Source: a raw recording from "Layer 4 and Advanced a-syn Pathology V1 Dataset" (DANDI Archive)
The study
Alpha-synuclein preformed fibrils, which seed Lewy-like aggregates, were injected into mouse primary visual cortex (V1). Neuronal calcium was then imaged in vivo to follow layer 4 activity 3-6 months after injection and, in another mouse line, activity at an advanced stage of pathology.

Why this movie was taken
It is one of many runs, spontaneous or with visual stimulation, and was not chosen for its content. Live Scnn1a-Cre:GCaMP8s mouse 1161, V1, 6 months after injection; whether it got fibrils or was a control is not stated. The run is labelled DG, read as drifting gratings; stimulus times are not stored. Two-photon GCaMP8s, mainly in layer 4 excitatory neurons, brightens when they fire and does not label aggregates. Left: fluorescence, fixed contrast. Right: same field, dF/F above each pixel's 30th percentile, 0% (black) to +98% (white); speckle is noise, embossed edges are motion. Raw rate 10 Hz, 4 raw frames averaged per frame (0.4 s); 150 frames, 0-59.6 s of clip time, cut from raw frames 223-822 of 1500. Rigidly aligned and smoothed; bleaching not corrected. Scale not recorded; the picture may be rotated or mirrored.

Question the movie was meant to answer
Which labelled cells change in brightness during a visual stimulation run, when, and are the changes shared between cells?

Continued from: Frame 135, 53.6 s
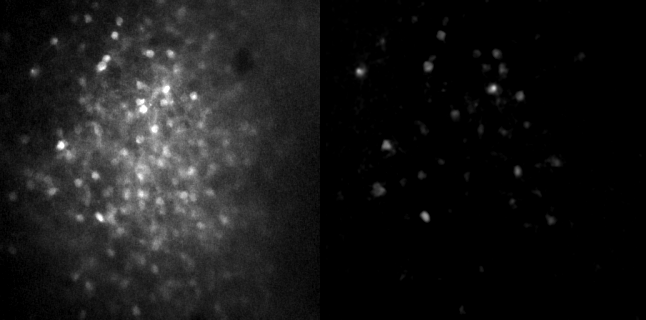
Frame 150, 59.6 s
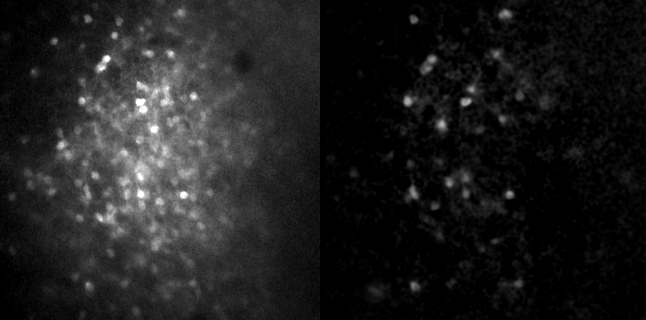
After a brief dip at 54.8 s, a group of layer 4 neurons is recruited nearly together and partly recruited again at the end. The isolated upper-flank neuron sags, rebounds by 56.0 s and is at baseline by 56.8 s, while the upper-core neuron stays strong until 55.6 s and then fades within about a second. Between 55.2 and 56.0 s several upper-core cells, a flank cell and the member of the touching upper-flank pair that had been dark all rise, raising the count of clearly active somata from about 2 to 11. A lower-central neuron joins by 55.2 s, an upper-edge one by 56.0 s and a lower-border one by 56.4 s. When the background drops at 57.6 s, the lower-central and lower-border cells stay moderate and the upper-edge one faint, which supports real firing in the first two.

By 59.6 s the flank cell, one of the upper-core cells and a central cell strengthen together again to about 60%, after weakening between 56.4 and 58.0 s. The same cells rising in two successive episodes makes shared input more likely, though only two episodes are seen and diffuse signal rises with both.

Across the clip, activity is sparse and changing, with only brief, partial synchrony. Without stimulus times, grating responses cannot be separated from spontaneous activity, nor any effect of alpha-synuclein identified.

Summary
Layer 4 excitatory neurons receive thalamic visual input and recurrent cortical input. GCaMP8s in them brightens as spikes admit calcium. Here, firing stayed sparse, and its members changed from second to second. Some neurons were bright for several seconds, longer than one transient should last (half-decay about 0.2 s in mouse brain, PMC10060165), so they probably fired repeatedly. Others showed short bursts.

Small groups sometimes rose nearly together, at 4.8, 21.2, 33.6 and 55.2 to 56.0 s, then diverged; other onsets, as at 9.2 to 10.8 s, were staggered. Lulls came at 38.0 to 42.4 s and 46.0 s, and a central group followed at 49.6 s. Different cells led at 59.6 s.

The diffuse signal, probably neuropil plus out-of-focus cells, rose and collapsed repeatedly, by up to 14% in one frame, while strong somata persisted, as at 12.0 and 34.0 s. Brain movement smeared the cells at 6.0, 25.6 and 42.4 s, and probable displacement hid some at 34.8 and 52.4 s. Their return in the same arrangement argues against silencing. Labelled tissue is about 14% dimmer in the last quarter than in the first, from bleaching or waning activity, which makes early frames look busier.

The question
The movie answers this partly. It shows which cells change and when: a central neuron and scattered others at 12.0 s, an isolated upper-flank and a lower-flank neuron at 26.4 s, two separated neurons from 33.6 s, and another set at 59.6 s. Sharing is brief and partial. Matched onsets at 33.6 s gave way to divergence by 36.0 s. Touching neighbours often differed, and after subtracting the local background their traces were barely more alike than those of distant cells (median correlation 0.07 against 0.02 to 0.04). This fits the weak clustering of tuning known in mouse V1 (PMC4974656). Only at 4.8 and 6.8 s did more cells start together than in shuffled traces, and the second followed brain movement. Fieldwide changes in diffuse signal are more widely shared. They scale with tissue brightness and are sometimes regional, so stray light explains them poorly. A spontaneous run from the same mouse, one month earlier, shows equally large drops, so they need no grating. Focus or a change common to the whole image may contribute. Without stimulus times, grating responses cannot be identified. Without treatment information or a control, no alpha-synuclein effect can be inferred.

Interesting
1. Touching upper-flank neurons fire together at 13.6 to 14.0 s, trade dominance at 20.8, 52.4 to 53.2 and 56.8 s, and are both raised at 59.6 s. They may share some input but differ in tuning. Confidence is moderate, because signal from one can contaminate the other. Neuropil-corrected traces with known grating directions would test this.

2. The brightest soma in the upper core stays at or below about 30% dF/F throughout the clip and rarely passes 25%. It may hold more indicator or more resting calcium, or fire so steadily that its baseline is raised. The low dF/F is fairly certain; its cause is not. Lifetime imaging with a calibrated calcium sensor, targeted recording and later aggregate staining could separate these.

3. The isolated lower-flank neuron is modestly raised at 12.0 to 13.6 s, strong from 33.6 to 36.0 s and moderate again at 39.6 s, with other cells leading in between. It may be recruited by a recurring stimulus or a spontaneous network state. Confidence is low with so few events. Aligning the full run to grating, running and pupil records, and comparing it with a grey screen, would test this.

